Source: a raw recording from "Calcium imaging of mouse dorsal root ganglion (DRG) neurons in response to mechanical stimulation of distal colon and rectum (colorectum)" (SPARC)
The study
The authors image mouse dorsal root ganglia (DRGs) ex vivo, still connected to the distal colon and rectum, to characterize sensory neurons' responses to mechanical and chemical stimulation of the colorectum and map where those neurons lie.

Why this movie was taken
It is one of many recordings across ganglia, animals and stimuli, not chosen for what it shows. L1 DRG, male mouse, 22.8 weeks, zymosan group (not explained in the record). Stimulus, read from the file name: mucosal shear, fluid flow along the colorectal lining; onset times not recorded. VGLUT2 sensory neurons express the calcium sensor GCaMP6f (brighter when calcium rises); only a small share of a ganglion's neurons serve the colon. Widefield. Top: fluorescence, reduced in size. Bottom: same field, aligned, each spot's rise over its baseline relative to its surroundings (black none, white 4%), lightly smoothed in space and time; it hides field-wide changes, and focus shifts, movement or drifting debris can light it up. Rings or crescents there during tissue shifts are probably dust. 175 frames, 0 to 34.8 s, one in 12 of 2100 kept, so brief events can be missed. Scale not recorded.

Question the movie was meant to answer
Does fluorescence change in any cells of this ganglion during the recording with mucosal shear and, if so, where, when and for how long?

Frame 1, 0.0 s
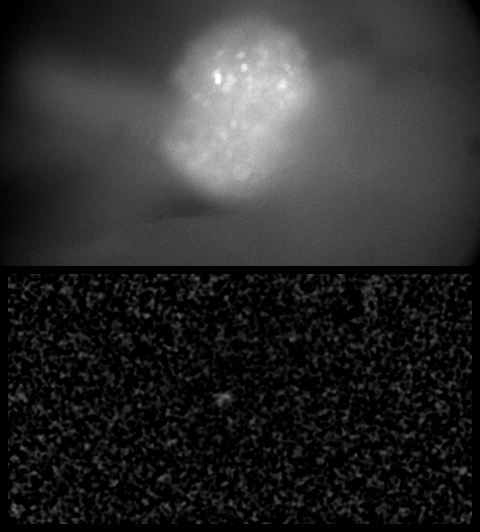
This L1 dorsal root ganglion is a packed cluster of sensory cell bodies, each sending one axon branch to the periphery and another to the spinal cord. In general, colonic afferents from this level run in the splanchnic nerves. When shear deforms the mucosa, mechanically gated channels in their endings can trigger spikes; if these invade the soma, they open voltage-gated calcium channels, and GCaMP6f in the VGLUT2 neurons brightens within a fraction of a second, then fades more slowly. The experiment asks which few somata, among many serving skin, muscle and other organs, respond to flow along the lining.

Most neurons are now at rest. The ganglion glows diffusely, with a handful of bright somata in its upper half, but these show no rise over baseline, so their brightness probably reflects high sensor expression or steadily raised calcium rather than firing. One exception is a faint, cell-sized patch, around 1–2% above baseline, which lines up with a modestly bright soma near the ganglion's middle. That neuron may be active already, or recovering from earlier or spontaneous firing; whether flow has begun is unknown. A slight focus offset could also produce it, so its time course will decide.

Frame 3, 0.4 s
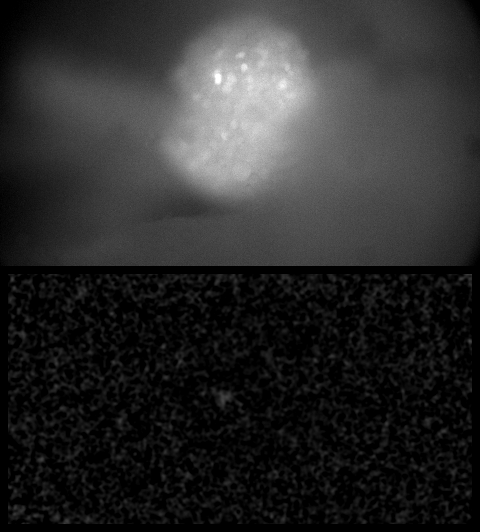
The mid-ganglion neuron still carries its small excess of fluorescence, while no other soma joins it, so nothing here suggests that flow has recruited new afferents. Its patch stays in the same place at 0.2 and 0.4 s and seems to dim slightly, from roughly 1–2% toward 1% above baseline. That persistence makes a chance flicker less likely, although smoothing over time links these frames.

If the dimming is real, the neuron is probably past its last spikes: its pumps and exchangers would be clearing calcium from the soma while GCaMP6f releases its bound calcium, a decay that in general takes from a few tenths of a second to seconds. A small focus drift could still mimic this. The background speckle also fades, most likely because the smoothing has more frames to average, so that loss says nothing about other neurons calming down.

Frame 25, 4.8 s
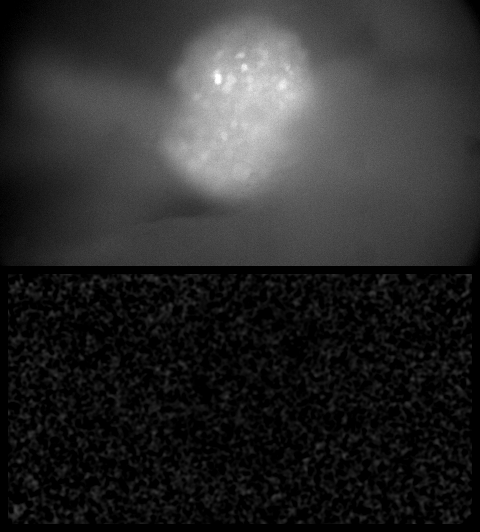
The mid-ganglion neuron has returned to baseline, and the ganglion is now quiet. Its small excess persists at 1.2 s, is barely distinguishable at 1.8 s and is lost in the speckle from 2.6 s onward, with no rebound by 4.8 s. A steady one-way decline over about two seconds, confined to one soma, fits calcium clearance after a short burst that ended before or near the start of the recording. We never saw its rise, so the neuron cannot be tied to shear; spontaneous firing would leave the same tail. A focus drift settling early is still possible, but would more likely have affected the other bright somata too.

None of those somata rises, so any flow so far has not visibly recruited an afferent here. A faint patch at 4.0 s lies outside the ganglion and is gone by 4.8 s, so it is probably drifting debris rather than a neuron.

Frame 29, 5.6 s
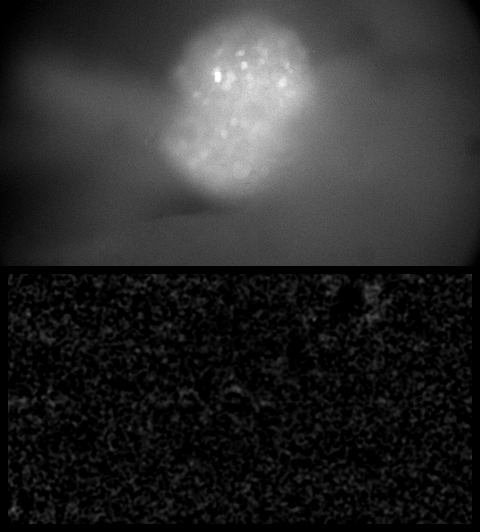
The ganglion is being moved, but its neurons show no convincing calcium response. Between about 5.2 and 5.6 s the somata shift together by roughly a fifth of a cell diameter, and the upper half moves slightly further than the lower, as a tilt or gentle stretch would cause. The somata stay equally sharp, so the tissue has moved sideways rather than changed focus. Fluid entering the colorectum could tug the ganglion through its attached nerve, but bath flow or handling could do the same, so this movement does not date the onset of shear.

From 5.4 s a faint arc, about 1% above baseline, appears in the mid-ganglion. A soma filling with calcium through its membrane channels should brighten across most of its body, whereas this is a thin crescent that emerges as the tissue shifts, so dust is likelier than firing. A broader patch rises beside a dark zone well outside the ganglion, where there are no sensory somata; it is probably a displaced shadow. The brightest somata stay at baseline, giving no sign that afferents have been recruited.

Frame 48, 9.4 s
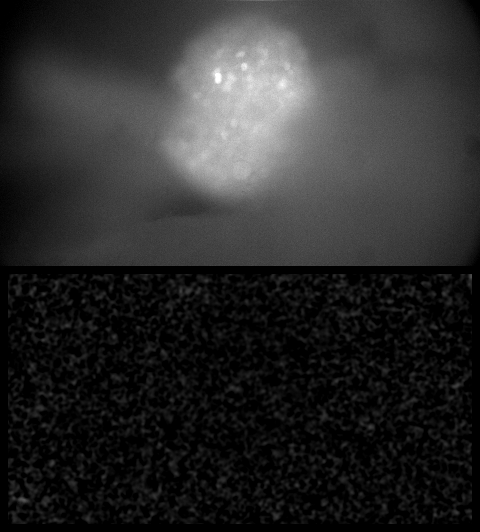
The ganglion's neurons stay at rest through this interval, with no soma showing a calcium rise that stands out from the noise. The mid-ganglion crescent lingers at 6.2 and 6.8 s, fades by 7.6 s and is lost by 9.4 s. It never fills into a cell body, and while it is present a faint straight line crosses the whole field at nearly the same level. No neuron could make that line; it is probably a fixed camera or dust pattern exposed by the shift, which strengthens the case against firing. As it fades, the ganglion creeps back over about three seconds and recovers roughly two-thirds of its displacement, with its somata as sharp as before; such slow recoil suits tissue relaxing on its nerve after a tug.

A compact spot at 8.2 s lies far outside the ganglion and has nearly gone by 9.4 s, so it is probably debris.

Either flow has not begun, or it is driving no visible afferent here hard enough to load its soma with calcium. The second would be unsurprising, since few neurons in a ganglion serve the colon.

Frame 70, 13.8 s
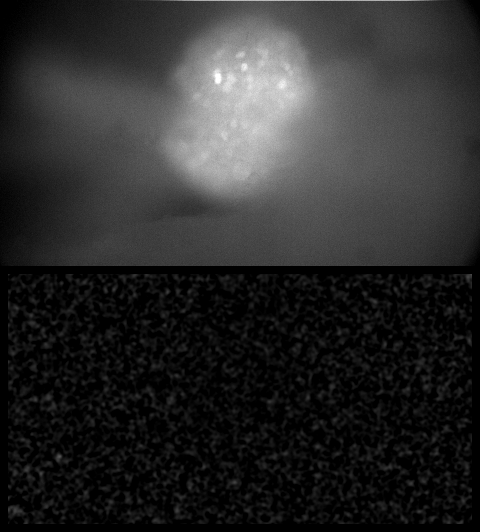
Most of the ganglion stays at rest, but one spot near its narrowed waist, just inside the margin, may be a neuron firing briefly. A barely visible patch there at 10.8 s is gone at 11.6 and 12.4 s. A clearer, compact one appears at the same place at 13.0 s, roughly 1% above baseline, and has vanished by 13.8 s. A spike or two could produce such a short signal, loading the soma with little calcium that is quickly cleared.

The return to one location favours a cell over random speckle, and the ganglion is nearly still. However, no distinct soma stands out there, and a similar spot at 13.8 s lies well outside the ganglion, where no sensory somata sit. I would call it a candidate, not a response. Spontaneous firing would look the same as shear-evoked firing, and the bright somata remain at baseline, so there is still no sustained or shared recruitment of afferents.

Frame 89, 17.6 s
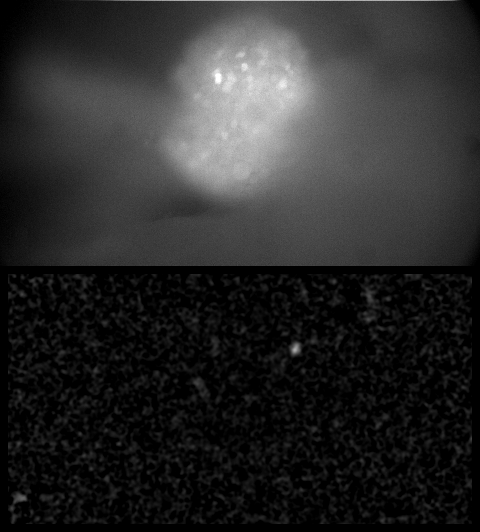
One neuron in the upper part of the ganglion, near its margin, is probably gaining calcium, the most persistent signal so far. It appears beside a bright soma at 14.4 s, wavers until 16.4 s, then strengthens to roughly 2–3% above baseline by 17.6 s. A single spike would give a fast rise and then decay; this slow, uneven climb fits repeated firing that brings in calcium faster than pumps remove it. Sustained flow could drive that, but so could spontaneous firing.

In the lower half, a second neuron probably fires briefly. A compact, soma-sized spot rises from about 16.0 s, peaks near 2% at 16.4 s and is back at baseline by about 17.5 s, standing well above the speckle. In similar ganglia a single spike usually raises GCaMP6f by over 3%, with recovery in 1–2 s (PMC6513768), so one or a few spikes would be enough.

The faint double patch near the waist is two neighbouring spots. One is the 13.0 s candidate; the other, about a soma width away, brightens to 1–1.5% at 16.0–16.4 s, alongside the lower-half neuron, and is a candidate third cell.

The whole field dims by 1–2% from about 15.8 s, but the ganglion hardly moves, and such a shared change cannot make spots that come and go. Most neurons stay at baseline.

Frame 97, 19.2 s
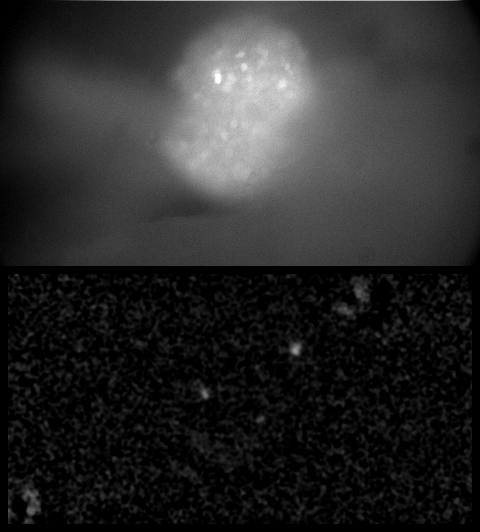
The upper neuron holds its calcium rather than climbing further: its spot stays at roughly 2–3% above baseline throughout, with only small wavering. A soma left to clear its calcium after one burst would normally dim noticeably over 1.6 s, so this plateau suggests that continued spiking is bringing calcium in about as fast as pumps remove it. A lasting displacement of the bright soma beside it could also give a steady signal, though that soma has shifted by only about 1–2% of its width. The flow timing is still unknown.

The lower-half neuron that brightened at 16.4 s rises again from about 18.8 s, to 1–1.5% at 19.0 s, and is already weaker at 19.2 s. Recurrence in the same small spot makes a cell much more plausible than speckle.

The waist neuron rises with it. The nearer of the two waist spots dims until about 18.2 s, then returns to about 1–2% at 19.0 and 19.2 s as a single compact spot, while its neighbour fades. This is the second time these two somata have brightened within a fraction of a second of each other, which hints at a common drive, though two coincidences are few.

Patches outside the ganglion grow over the same period, probably drifting debris. Most somata stay at baseline.

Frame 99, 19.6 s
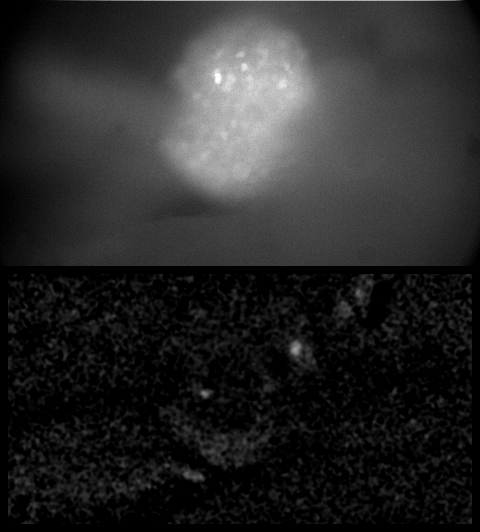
The field is losing light while the ganglion stays in place, and the upper and waist neurons keep their calcium signals. Between 19.2 and 19.6 s fluorescence falls together over somata and empty bath, by about 3% across the ganglion, yet the somata move by no more than about 2% of their width. Calcium in sensory neurons could not darken the bath, so this is probably a drop in stray or excitation light. It accounts for the diffuse glow, up to about 1%, that appears along the ganglion's lower border by 19.4 s: light is lost unevenly between bright tissue and dark surroundings, whereas firing would mark separate somata. Someone working at the preparation could have caused it, but nothing here links it to flow.

The upper neuron's spot was up before the dimming and stays near 2–3%, so the light change did not create it. Its new faint tail and the dark area beside it probably come from the uneven dimming.

The waist neuron holds at roughly 1–2%, and nothing in a field-wide loss of light would keep a single soma raised, so the case for a second active cell grows. The lower-half spot has nearly faded by 19.4 s, about as quickly as after its brightening at 16.4 s, which fits another brief discharge of the same neuron.

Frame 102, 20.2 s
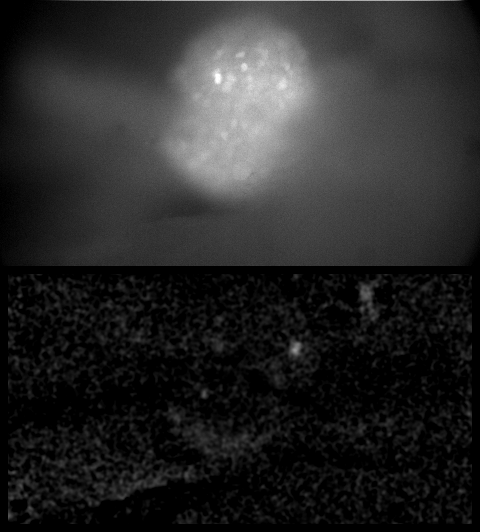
The waist neuron appears to be clearing its calcium, while the upper neuron remains raised. The waist spot peaks at 19.8 s, weakens at 20.0 s and is barely above the speckle by 20.2 s, so its clear signal lasted only about a second. That fits a short burst of spikes followed by calcium extrusion and buffering. The somata stay equally sharp and in place, so defocus is not the reason for the loss, and the dimming of the field persists while this one spot falls.

The upper neuron holds near 2%, and its spot stays compact as the faint tail beside it weakens. Its outlasting the waist signal by this much fits continued firing in one cell rather than a shared burst, though other causes of a steady rise are not excluded.

The field is now about 4–5% dimmer over the ganglion than at 19.2 s, and the loss is nearly the same amount of light everywhere. With less haze, bright structures stand out more against their surroundings, which explains the glow along the lower border and a faint apparent rise in the brightest soma of the upper half. Neither is evidence of firing. No other soma shows a distinct rise, so nothing suggests wider recruitment of afferents.

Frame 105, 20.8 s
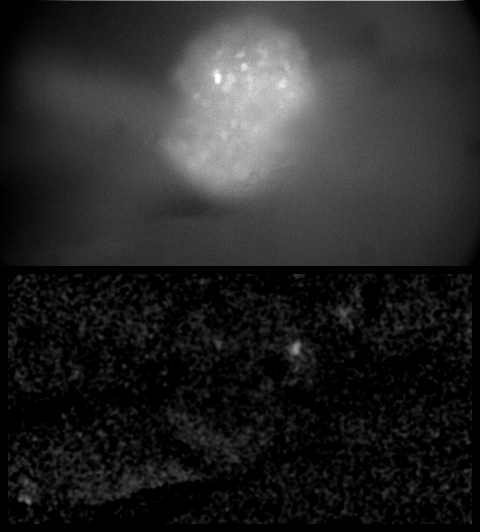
The upper neuron keeps its raised calcium while the waist neuron finishes returning to baseline. The upper spot stays compact and at roughly 2% through 20.8 s. The somata hold their position and sharpness; they look crisp because the field is still dimmer than before 19.2 s, with less haze over them. A signal that keeps its level through this change of light is easier to explain by calcium in a cell, probably held up by continued spiking. The dark hollow and faint halo beside it arose with the dimming, so its exact level remains a little uncertain.

The waist spot fades at 20.4 s and is lost in the speckle by about 20.8 s without rebounding, consistent with calcium clearance after a brief burst. Nothing in the focus or the light changes enough over this interval to have removed it.

The glow along the lower border persists as long as the light stays low, which fits an effect of illumination rather than of neurons. Outside the ganglion, one patch moves steadily over the interval, as drifting material would and a fixed soma would not. No further afferents are visibly recruited.

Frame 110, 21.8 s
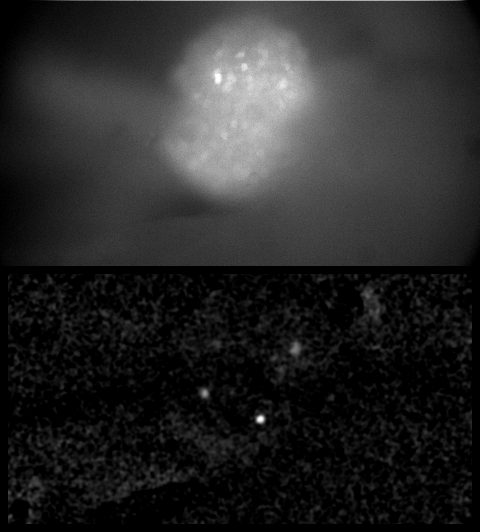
Two neurons in the lower part of the ganglion are now firing, in the clearest calcium responses so far. One, toward the margin of the lower half, leaves baseline at 21.0 s, passes about 2% at 21.2 s and reaches the 4% display ceiling by about 21.6 s, where it stays, so its true peak is hidden there; in the fluorescence itself it gains about 7% on its surroundings. It is the same soma that brightened briefly at 16.4 and 19.0 s. The second, the waist neuron seen at 16.2 and 19–20 s, starts at about 21.4 s and is still climbing, at roughly 2%, at 21.8 s. Both are compact, soma-sized and fixed in place, and the ganglion barely moves, so spikes opening calcium channels explain them far better than displacement. The field stays dim and steady throughout, so light does not explain them either. Their rises over several frames suggest trains of spikes, though smoothing blurs the onsets.

This is the third time the pair has started within about half a second of each other, which fits a shared drive such as shear. The 0.4 s stagger could reflect different thresholds or receptive fields, but unrecorded flow timing leaves coincidence possible.

The upper neuron dims slightly, to just below 2%, so it is not joining this new activity.

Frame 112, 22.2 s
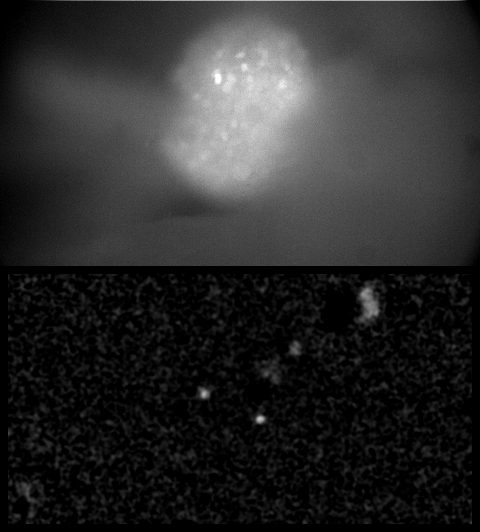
The two lower neurons have fallen out of step: the marginal one, which fired first, has begun to lose calcium, while the one nearer the waist is still loaded. The first drops below the 4% ceiling to roughly 3% by 22.0 s, then dims a little more by 22.2 s. Its spiking has probably slowed or stopped, so pumps and buffers now outpace entry, and the remaining signal could be slow clearance or sparser firing. The second rises slightly, to roughly 2–3%, and levels off, as expected when continuing spikes balance removal. This order follows their onsets, so each may be running its own burst after a shared trigger.

The lost light returns across the whole field between 21.8 and 22.2 s. The extra haze makes the lower half look softer, but it changes a soma's contrast by only a few percent of its rise, whereas the marginal cell's rise falls by nearly half. The lower-border glow disappears as the light returns, confirming that it was not neuronal.

The upper neuron fades to about 1–1.5%, partly perhaps because of the same transition. A diffuse patch growing between it and the lower pair has no soma-like outline, lies beside a dark area and appears as the light changes, so it is probably not firing.

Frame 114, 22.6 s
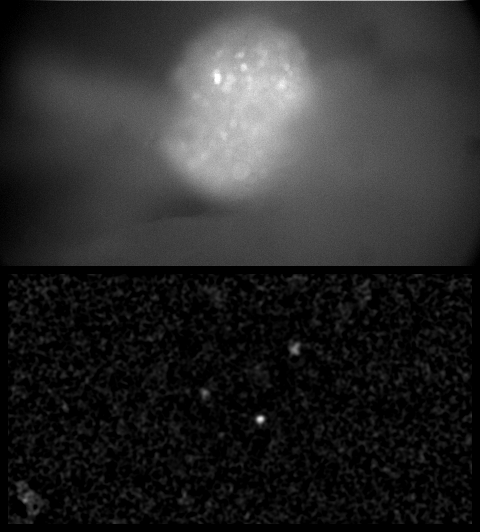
The two lower neurons have swapped roles: the one toward the margin regains its signal, from roughly 3% to near the 4% ceiling by 22.4 s and still there at 22.6 s, while the one nearer the waist falls steadily from roughly 2–3% to 1–1.5%. The marginal cell's dip was therefore a pause rather than the end of its burst: further spikes probably reloaded its soma before the calcium had cleared. Its neighbours stay equally sharp and the field's light is now steady, so the return is hard to blame on focus or illumination.

The same steadiness makes the waist neuron's decline easier to trust. Its spiking has probably slowed or stopped, leaving pumps and buffers to clear the calcium. If both cells sense shear, the difference could reflect a sustained versus a briefer response, though flow timing remains unknown.

The upper neuron stops fading and recovers toward 1.5–2%, with an irregular outline. Its dip coincided with the return of light to the field, so it may not reflect a real lull in firing. The diffuse patch between it and the lower pair almost vanishes now that the light has settled, again arguing against firing there.

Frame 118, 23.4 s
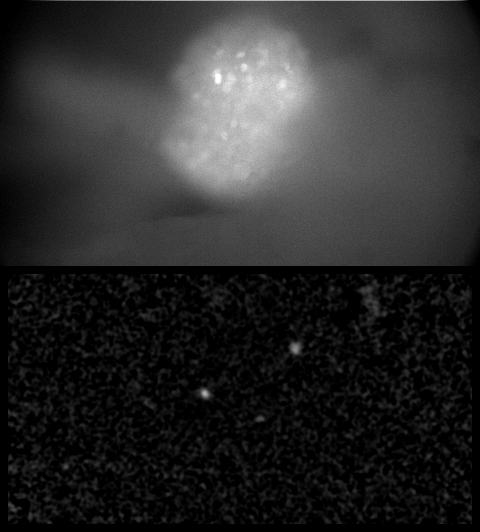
The two lower neurons have swapped roles again: the marginal one is clearing its calcium while the one nearer the waist reloads. The marginal soma falls from near the 4% ceiling to roughly 1–1.5% by 23.2 s, then nearly levels off. Such a quick loss is plausible for GCaMP6f once spiking stops or becomes sparse; in similar ganglia single-spike signals return to baseline within 1–2 s (PMC6513768). Sharpness does not change as it falls, so blur does not explain it.

The waist soma lingers near 1–1.5% until about 23.0 s, then climbs to 2–3% by 23.4 s, probably with a second burst in this bout. The sustained-versus-brief contrast I suggested at 22.6 s no longer holds; both cells now appear to fire intermittently. Separate bursts under shear or spontaneous firing could do this. Tilt is an unlikely cause of the opposite swings, because the ganglion moves by less than about 2% of a soma width.

The upper neuron holds at about 2% and its spot becomes compact again, supporting a persistent calcium signal. No further soma joins in.

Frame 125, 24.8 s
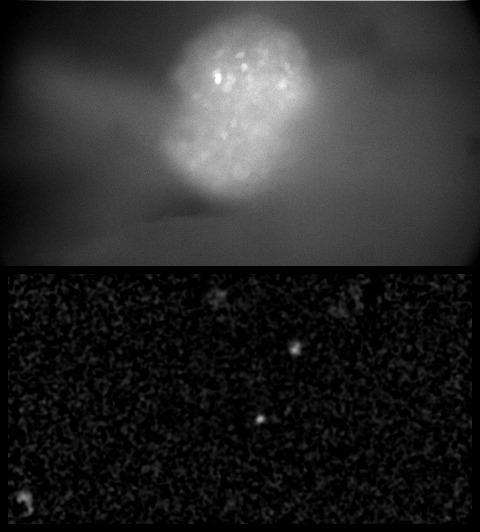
The two lower neurons trade places a third time. The one nearer the waist clears its calcium, falling from 2–3% to a trace by 24.6 s and into the speckle by 24.8 s, as expected if its burst ended and pumps and buffers took over. The marginal neuron finishes its own clearance first, reaching baseline by about 24.0 s, then reappears at 24.6 s and reaches roughly 3% by 24.8 s. This fast rise from baseline in the same soma suggests a new burst of spikes rather than lingering calcium.

Repeated bursts separated by recovery support intermittent firing, which irregular flow or spontaneous activity could produce. The ganglion keeps its position and sharpness throughout, so focus does not account for the marginal cell's rise. Unlike its earlier starts at about 16, 19 and 21 s, this burst begins without the waist neuron, so any common drive does not bind the two tightly.

The upper neuron holds near 2% throughout, so it shares neither rhythm. A diffuse patch near the ganglion's upper edge lacks a soma's outline and is probably not firing.

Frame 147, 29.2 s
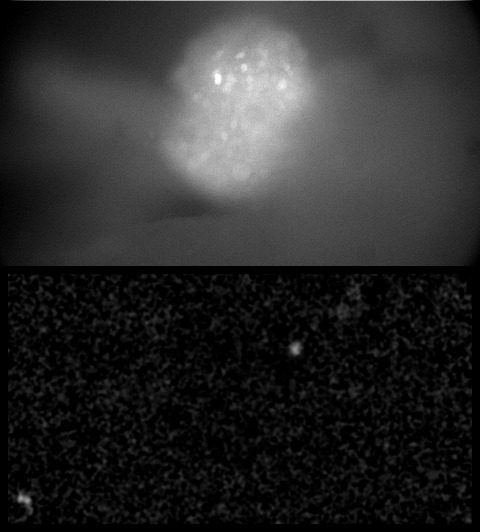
The marginal neuron ends another burst and both lower neurons fall silent, which suggests that the drive behind their intermittent firing has weakened or stopped. The marginal soma, already rising at 24.8 s, is at the 4% ceiling from 25.0 to 25.4 s, drops to about 1–1.5% by 26.2 s and is at baseline from about 27 to 29.2 s. This is the expected clearance once calcium entry stops. The waist neuron never returns. The lower somata stay equally sharp throughout, so blur explains neither the burst nor the silence.

Flow ending, receptor adaptation or a pause in spontaneous firing would all fit.

The upper neuron stays near 2%, compact and almost unchanging. From about 27 s the ganglion drifts by a few percent of a soma width, back to where it lay in the first five seconds, when this spot was dark; the signal nevertheless persists. That makes sideways displacement of the neighbouring bright soma a poor explanation and favours lasting calcium elevation. In similar ganglia signals begin to sum above about 0.5 spikes per second (PMC6513768), so modest steady firing could sustain it, although such a flat level could also be raised calcium without spikes. The diffuse patch at the upper edge fades by about 26–27 s without becoming a cell.

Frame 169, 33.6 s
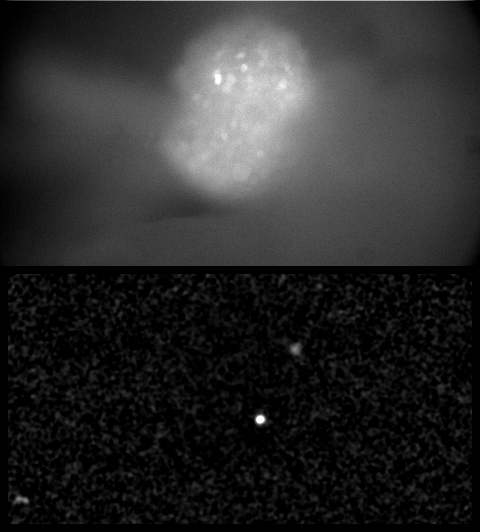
The marginal neuron of the lower half (identified by its position) is firing again, so my suggestion at 29.2 s that its drive had weakened or stopped was premature; that silence was only a pause. From baseline, its soma starts to rise at about 29.5 s, reaches the 4% ceiling by 30.0 s and stays there to about 31.2 s. It falls to about 1–1.5% by 32.3 s, then climbs again and is back at the ceiling from 33.0 s. The second climb begins before calcium has fully cleared, as expected if a new train of spikes outpaces the pumps.

At 33.6 s this cell stands out as a discrete round soma in the fluorescence itself, while its neighbours barely change, making focus or movement a poor explanation.

The waist neuron gives at most a faint answer: about 1% at its own position from 29.6 to 30.2 s, as the marginal burst starts, and nothing with the climb at 33 s. That brief overlap resembles their earlier joint starts, but it is close to the noise. Uneven flow over their receptive fields or spontaneous bursting would both fit.

The upper signal remains near 2% and unrelated to these bursts, with the ganglion still lying close to its starting position, so displacement remains an unlikely explanation.

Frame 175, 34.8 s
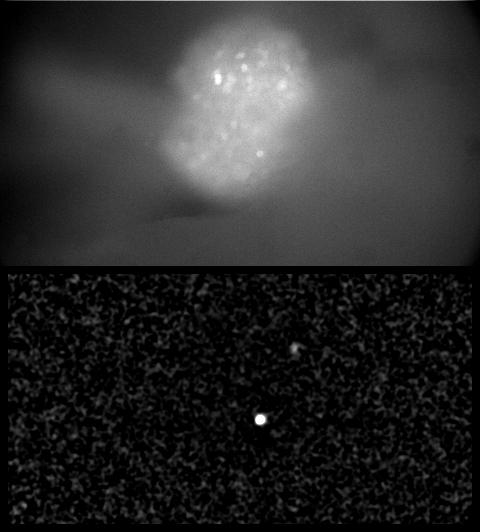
The marginal neuron of the lower half is still loading calcium as the recording ends, in its strongest response seen here. Its soma stays at the 4% ceiling from 33.6 to 34.8 s, so the contrast map hides any further climb, but in the fluorescence itself the cell goes on brightening, from about 11% to 21% above its resting contrast with its surroundings, roughly twice its level at 30.4 s. Calcium entry is therefore probably still outpacing the pumps, as a sustained spike train would cause. Focus and position do not change, so they explain none of this.

The waist neuron stays silent, and the upper signal remains near 2%. The coarser speckle at the end reflects fewer frames to average.

Overall, one neuron fires convincingly in repeated bursts: two small ones near 16.4 and 19 s, then stronger ones from 21 s. A second probably does so near 16 and 19–20 s and from 21.4 to 24.5 s, often starting with the first. A third, at the upper margin, holds a steady rise from about 14.4 s that displacement does not readily explain. Most never respond. Without flow timing, a shear response remains plausible but unproven, and this burst's end lies beyond the recording.

